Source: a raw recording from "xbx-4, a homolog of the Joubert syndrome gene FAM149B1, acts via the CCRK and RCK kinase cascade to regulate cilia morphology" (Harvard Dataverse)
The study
The authors film GFP-tagged XBX-4 in sensory cilia of live worms, wild type or dyf-18 mutant (DYF-18 is the worm's CCRK kinase), in amphid and AWA cilia (head) and phasmid cilia (tail), to make kymographs and measure particle velocities.

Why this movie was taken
It is one of several wild-type phasmid recordings. All recordings were deposited, including those filed as not moving or discarded, so particle movement should not be assumed. Grey is GFP::XBX-4 from the xbx-4 promoter (promoter and tag order inferred from the file name); dendrites and autofluorescence may also appear. One channel (488 nm), single plane, 512 x 512 px, 0.133 µm per pixel, 258 frames 0.301 s apart (0 to 77.3 s). No stimulus is recorded; age, immobilisation and body orientation are unknown. Frames are lightly smoothed, with fixed contrast and gamma 0.5 (bright spots may clip) and no bleach correction. The stack was apparently motion-aligned before deposit: shifting black borders and whole-image jumps or rotations can be artefacts. Material outside the focal plane is not seen.

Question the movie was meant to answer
Does GFP::XBX-4 move along wild-type phasmid cilia, and if so, in which direction and how fast?

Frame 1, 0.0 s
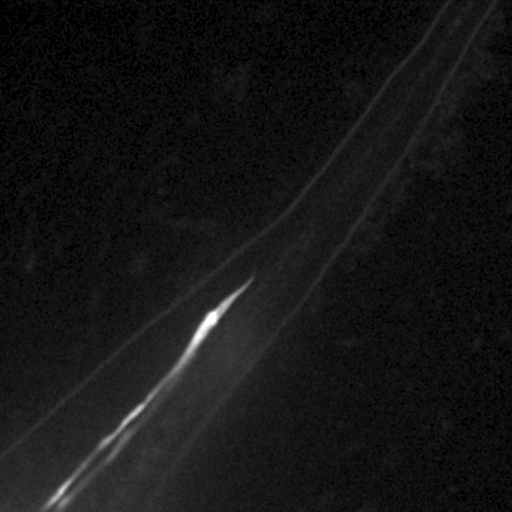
The system is a phasmid, one of the paired chemosensory organs in the worm's tail. Its two neurons, PHA and PHB, each send a dendrite backward to end in a single cilium inside a channel formed by sheath and socket glia. In other worm cilia, kinesin-2 motors (kinesin-II and OSM-3) carry IFT trains to the tip at roughly 0.5 to 1.3 µm/s and dynein-2 brings them back. The movie asks whether XBX-4 travels this way; such cargo would shift 1 to 3 camera pixels per frame and cross a cilium in about 10 s.

Here the body tapers between two faint cuticle outlines, so the tail tip lies beyond the tapered end of the labelled neurons. Two GFP::XBX-4-filled processes, most likely the PHA and PHB dendrites, converge and feed a very bright swelling, probably the dendritic endings and ciliary bases. A thinner spike continues about 8 µm tailward, the expected length of phasmid cilia, though the pair overlap and cannot be separated. XBX-4 is therefore present in both dendrites and cilia, apparently most concentrated near the base, where overlap and clipping prevent a fair comparison. Uneven brightness along the dendrites could be cargo, varicosities or focus; one frame cannot show whether anything is moving.

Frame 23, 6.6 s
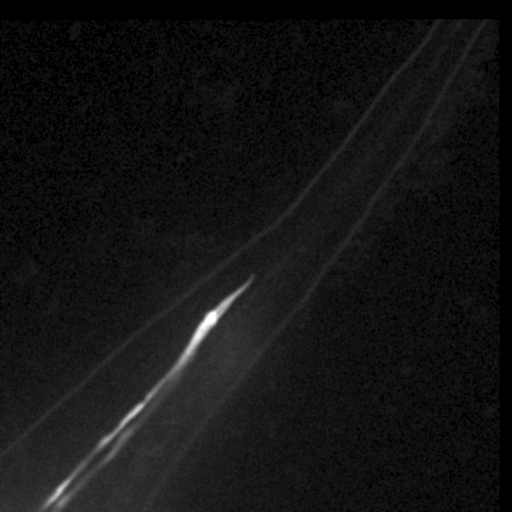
The XBX-4 distribution holds nearly steady over these 6.6 s. The bright swelling at the presumed ciliary bases and the tapering ciliary spike keep their shape and length, and the cilia dim by only about 5%. No distinct XBX-4 particle can be followed along the spike, even at the full 0.3 s sampling. Balanced traffic of faint trains in a bright cilium would look the same.

Weak streaks do slide along the cilia toward the base at roughly 0.4 µm/s, but they are probably not dynein-driven return traffic. The tail drifts tailward at about 0.5 µm/s, and the alignment removes that drift, so any fixed unevenness in the camera or illumination slides the opposite way at just this speed. Retrograde trains in phasmid cilia run faster, near 1.7 µm/s (PMC5331336).

In the dendrites the brightest stretches stay in place, whereas cargo moving at IFT-like speeds would have travelled about 3 to 9 µm. They are therefore probably varicosities, stalled pools of XBX-4, or parts lying in better focus. The dendrites creep sideways by 0.1 to 0.2 µm relative to the cilia, as if the tail were bending slightly.

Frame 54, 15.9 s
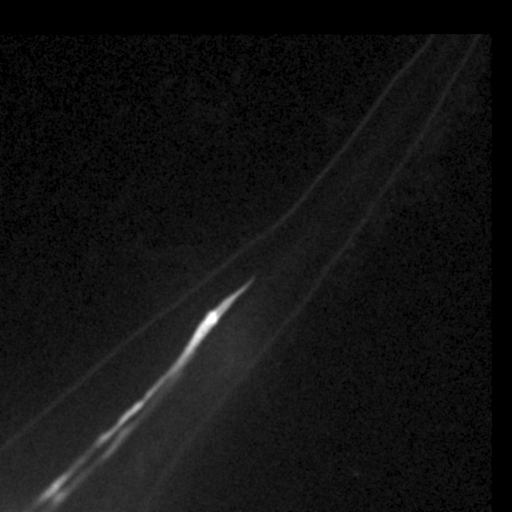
The phasmid cilia keep their shape and length while their XBX-4 signal fades by about 15%, too gradual to be single trains leaving. Bleaching, a slow change of focus or net loss could each cause it. No XBX-4 particle can be followed to or from the tip. Weak streaks still slide toward the base, but they slow to about 0.2 µm/s exactly as the tail's drift slows, so they remain a by-product of drift correction rather than transport.

The main dendritic bright stretches keep their positions along the dendrites, while IFT-speed cargo would have covered about 5 to 12 µm. This strengthens the case for varicosities or anchored XBX-4.

The main event is mechanical. The dendrites creep sideways by about 0.3 µm, and the nearby cuticle shifts the same way. Then, at 15.9 s, the parts farthest from the cilia jerk a further 0.4 µm from one frame to the next. They blur and lose about a quarter of their peak brightness in that same frame, so the sudden softening reflects movement, probably a twitch of the tail, rather than lost XBX-4. Whole-tail drift averages roughly 0.25 µm/s.

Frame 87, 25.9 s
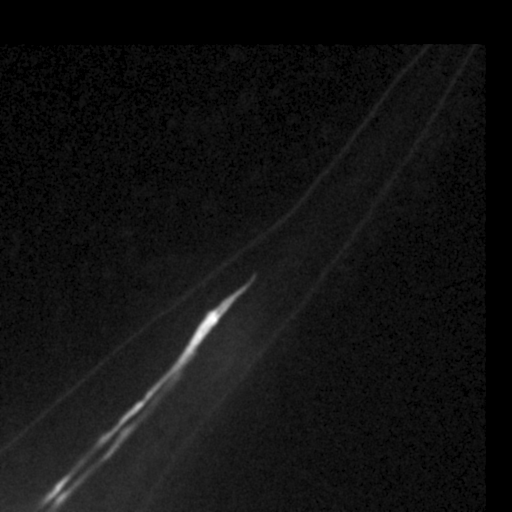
The tail springs back from its twitch: within about 0.6 s the far dendrites return by roughly 0.3 µm, and over the next 2 s they regain most of their brightness. After that the dendrites and cuticle hardly shift.

A slower change follows. The initially brighter dendrite fades by 15 to 25%, while its partner gains roughly 15 to 30% far from the cilia. Two neighbouring dendrites changing in opposite directions is what a slight roll or tilt through the focal plane would produce, so it need not mean that XBX-4 moved between compartments. The cilia dim by a further 15 to 20% along their inner half, yet the tip brightens and its visible end reaches about 0.5 µm farther. Phasmid cilium tips commonly bend out of the focal plane (PMC5331336), so the tip is probably tilting into focus, although some arrival of XBX-4 there cannot be excluded.

No XBX-4 particle can be followed along the cilia, and the dendritic bright stretches hold their axial places to within about 0.3 µm, still favouring varicosities or anchored XBX-4. Whole-tail drift slows to roughly 0.16 µm/s, and the weak base-directed streaks in the cilia slow with it.

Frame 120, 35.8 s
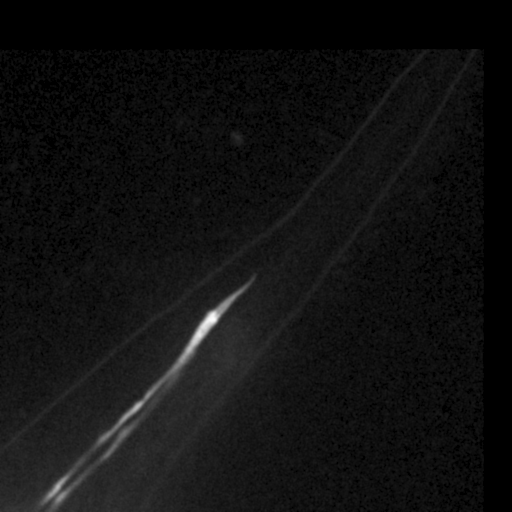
The phasmid cilia keep their roughly 8 µm taper and slight tip curve while slowly losing another tenth of their XBX-4 signal. No particle can be followed between base and tip, and motion toward the tip is no commoner than motion toward the base. The presumed basal pool, no longer clipped by the end of this interval, fades too.

A sudden step at about 30.5 s helps explain the slow changes. Between one frame and the next, the initially brighter dendrite gains about 13% and its partner loses about 20%, while the inner cilia brighten by 6% and the ciliary tip dims by a fifth. Protein cannot redistribute over tens of micrometres in 0.3 s, so the neurons must have shifted slightly relative to the focal plane. The slower, opposite drifts in dendrite brightness before this step are therefore probably focus as well. The tip ends a little brighter than at the start of the recording, a gain small enough to be focus too.

The dendritic bright stretches hold their places, where steadily moving cargo would have gone 5 to 13 µm. Whole-tail drift has fallen to roughly 0.07 µm/s, making this a cleaner stretch for measuring motion. Faint specks that come and go outside the cuticle are not neuronal XBX-4; they are probably material drifting in the medium.

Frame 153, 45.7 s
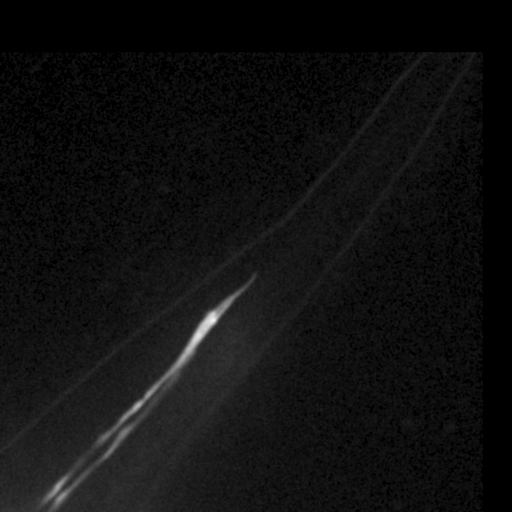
The phasmid cilia keep their length, taper and tip curve, but the XBX-4 signal continues to fall, by about 15% in both the cilia and the presumed basal pool. No particle can be followed along them.

The profile itself is informative: XBX-4 is brighter along roughly the first half of the cilia and fainter in the thin tailward half, at a ratio that stays near 0.4 as both halves fade. Phasmid and amphid channel cilia have doublet microtubules in a proximal segment and singlets in a narrower distal one (PMC4263411), so less volume or fewer binding sites distally could explain this. One cilium of the overlapping pair reaching farther would look similar.

At 39.7 s the tail twitches: the far dendrites jerk about 0.5 µm sideways relative to the cilia and return in under a second, probably through a brief muscle contraction. The dendritic bright stretches ride along and keep their axial positions, again favouring varicosities or anchored XBX-4. The initially brighter dendrite loses about a fifth of its brightness while its partner holds or gains slightly, more like continued roll through focus than bleaching alone. Whole-tail drift is only about 0.05 µm/s, too slow to mimic IFT.

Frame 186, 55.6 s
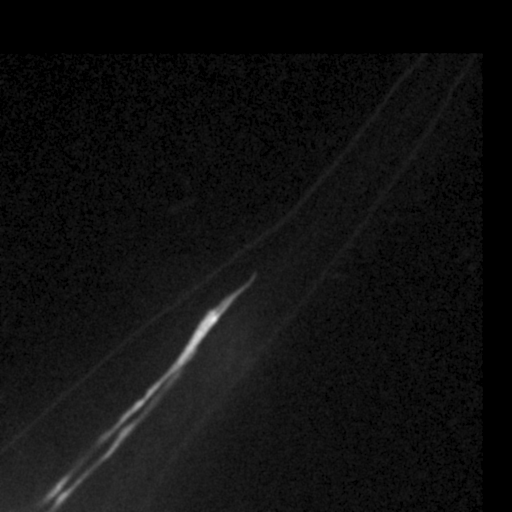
The phasmid tail twitches repeatedly in this interval, at about 46.7, 50.0, 53.3 and 55.1 s. Each time the far dendrites jerk 0.2 to 0.4 µm sideways relative to the cilia and settle back within about a second. The quick return and the larger excursion farther from the cilia fit small contractions bending the tail, not growth or transport.

Between twitches the cilia keep their shape while losing a further 15 to 20% of their XBX-4 signal, and the presumed basal pool about 13%. No particle can be followed along the cilia, and neither direction of motion stands out at the full 0.3 s sampling. Whole-tail drift has almost stopped, at about 0.02 µm/s, so it cannot hide IFT here; any trains must add little to the bright cilium.

The dendritic bright stretches keep their places, while the initially brighter dendrite dims by about a fifth and its partner brightens by 10 to 15%, consistent with continuing roll or tilt. In other work, worm dendrites carry mostly minus-end-out microtubules, and the channel protein OCR-2 travels along phasmid dendrites toward the ciliary base (PMC9300729). If XBX-4 arrives that way, its carriers are too faint to follow here.

A faint streak about 3 µm long appears outside the cuticle, probably a bacterium or debris in the medium.

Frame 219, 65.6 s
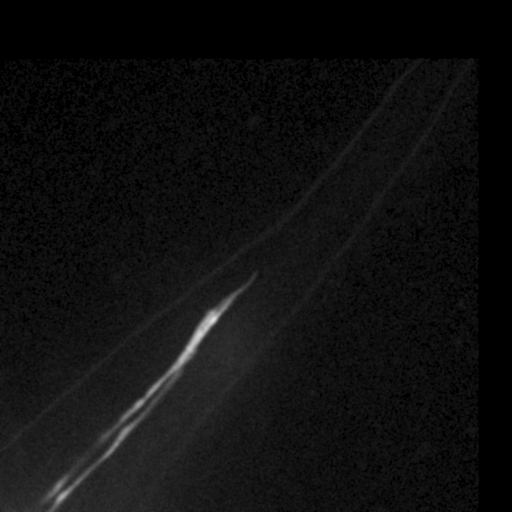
The phasmid neurons keep the same XBX-4 layout while its brightness keeps changing. The cilia lose about a fifth of their signal in 10 s and the presumed basal pool about an eighth, with bleaching, focus or net loss still not separable. The initially brighter dendrite also dims by about a fifth, but its partner brightens by roughly as much, so roll or tilt through focus is certainly part of it. No particle can be followed along the cilia. One possible reason is that much of the XBX-4 diffuses freely or binds the axoneme or membrane, masking a small fraction riding IFT; in phasmid cilia the channel OCR-2 moves mostly by diffusion, with less than 20% by IFT (PMC9300729).

The dendritic bright stretches stay within about 0.5 µm of their positions relative to the cilia, limiting any net movement to roughly 0.05 µm/s over this interval, far below motor-driven cargo. They remain best read as varicosities or anchored XBX-4.

The tail twitches again at about 58.4 and 60.2 s, jerking the far dendrites 0.3 to 0.4 µm for under a second. Whole-tail drift resumes, mostly in the second half, averaging about 0.09 µm/s along the body axis; it is too slow to mimic IFT. Faint bodies come and go outside the cuticle, supporting loose material in the medium.

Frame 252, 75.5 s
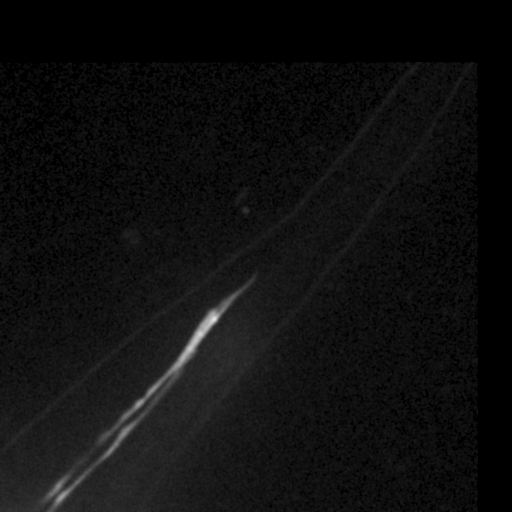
The phasmid neurons end this interval with the XBX-4 layout they began with, but with far less signal: after 75 s the cilia are about 70% dimmer than at the start. Autofluorescence of the body has fallen by about 40% in the same time, so bleaching probably explains much of the loss, with focus adding to it. The ciliary tip is about as bright as at the outset, probably because it has tilted into focus.

A second sudden step supports the focus reading. At 74.9 s the initially brighter dendrite gains about 30% and its partner loses about 20% within one frame, while the inner cilia and the presumed bases brighten by 12 to 15% and the tip dims slightly. Such an instant, opposite change must come from a shift relative to the focal plane. True net loss of XBX-4 from the cilia cannot be measured against it.

Twitches at about 66.5 and 71.9 s again jerk the far dendrites briefly sideways. The dendritic bright stretches stay in place, and no particle can be followed in either compartment; balanced IFT, diffusion or stable binding all remain possible.

The bright swelling is about 8 µm long, while the phasmid periciliary compartment spans only about 1 µm (PMC11043347), so it probably includes side-by-side distal dendrites, and part of its brightness may be overlap. Whole-tail drift is only about 0.06 µm/s.

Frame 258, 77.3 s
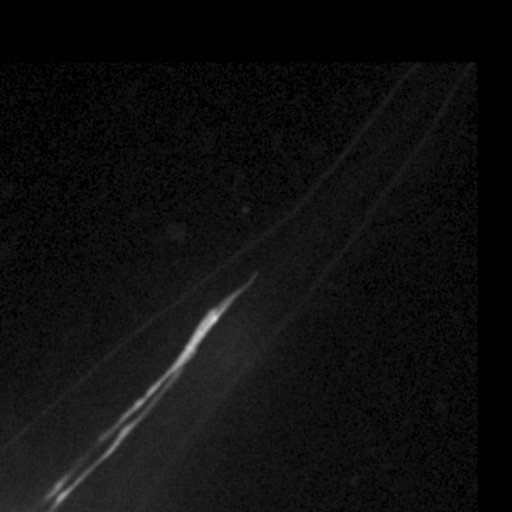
The phasmid neurons keep the same XBX-4 distribution through the final 1.8 s, and now the cilia hold their brightness as well. Seen at the full 0.3 s, an IFT train would shift only about 0.15 to 0.5 µm per frame. Even so, no XBX-4 particle can be followed along the tapering cilia, and the dendritic bright stretches stay put. Faint cargo could still be masked by the bright cilia, and so short a window may simply miss it. Direction and speed remain unmeasured.

The clearest motion lies outside the worm. One faint body about 2.5 µm across covers about 5 µm, slowing from roughly 5 µm/s to a stop. A smaller elongated one turns and moves off at a similar initial speed, while a nearby speck stays fixed. Bacteria or debris carried by flow are likely; none of these reports XBX-4 transport.

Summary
Phasmid neurons PHA and PHB sense chemicals through cilia at the ends of their tail dendrites. Motors and diffusion can both supply proteins to such cilia. Here GFP::XBX-4 fills two dendrites, a bright swelling where they converge (probably the distal dendrites and ciliary bases) and roughly 8 µm of overlapping cilia.

From 0 to 77.3 s this layout persists: the cilia keep their taper, and the brightest dendritic stretches stay in place to within about 0.6 µm, probably as varicosities or anchored protein.

Brightness does change. The cilia dim steadily by about two thirds and the compact spot near their bases by at least half, while body autofluorescence falls by about 40%. The ciliary tip ends about as bright as it began. The initially brighter dendrite fades by more than half while its partner brightens by half or more. Sudden steps at 30.5 and 74.9 s partly reverse these dendrite changes within one frame, so roll, tilt or focus must contribute; bleaching probably explains much of the rest, and real loss of XBX-4 cannot be isolated.

The tail also twitches about ten times, first at 15.9 s and then from 39.7 to 71.9 s. Each twitch jerks the far dendrites 0.2 to 0.5 µm sideways for about a second or less. Whole-tail drift is fastest in the first 7 s, then slows.

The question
Not answered. GFP::XBX-4 occupies wild-type phasmid cilia in every frame, but no particle can be followed along them, even when every 0.3 s frame is used. In the first 25 s weak streaks run toward the base at 0.1 to 0.4 µm/s. They match the drift correction in speed and direction and slow with it, so they are most likely fixed camera or illumination unevenness, not retrograde transport. After 25 s, motion toward the tip and toward the base are equal within error. Repeated one-way passages adding about 12% or more to local brightness should have been detected; those adding 5% or less could be missed. Two sister wild-type recordings also showed no consistent direction. Weak or balanced IFT, diffusion and stable binding all remain possible, and this movie does not show that XBX-4 is immobile.

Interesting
1. The cilia lose signal faster than the spot at their bases, and faster than body autofluorescence. XBX-4 in the cilia may be replaced too slowly to offset bleaching, or the cilia may simply tilt out of focus. The fading is certain, its cause is not. FRAP below saturation, with refocusing and a second ciliary marker, would separate these.

2. XBX-4 is brighter in the inner half of the cilia than in the thin outer half, at a ratio near 0.4 that stays constant as both fade. It may favour the proximal segment, where doublet microtubules lie, or simply follow ciliary volume. Confidence is moderate, because one cilium may extend farther than the other. Labelling a single neuron with a soluble volume marker and OSM-6 would separate these.

3. Bright XBX-4 stretches remain fixed along both dendrites for 77 s, even through the twitches. They could be varicosities or anchored protein. Their stability is fairly certain, their nature is not. A cytosolic red marker would reveal swellings, and FRAP would show whether XBX-4 exchanges within them.

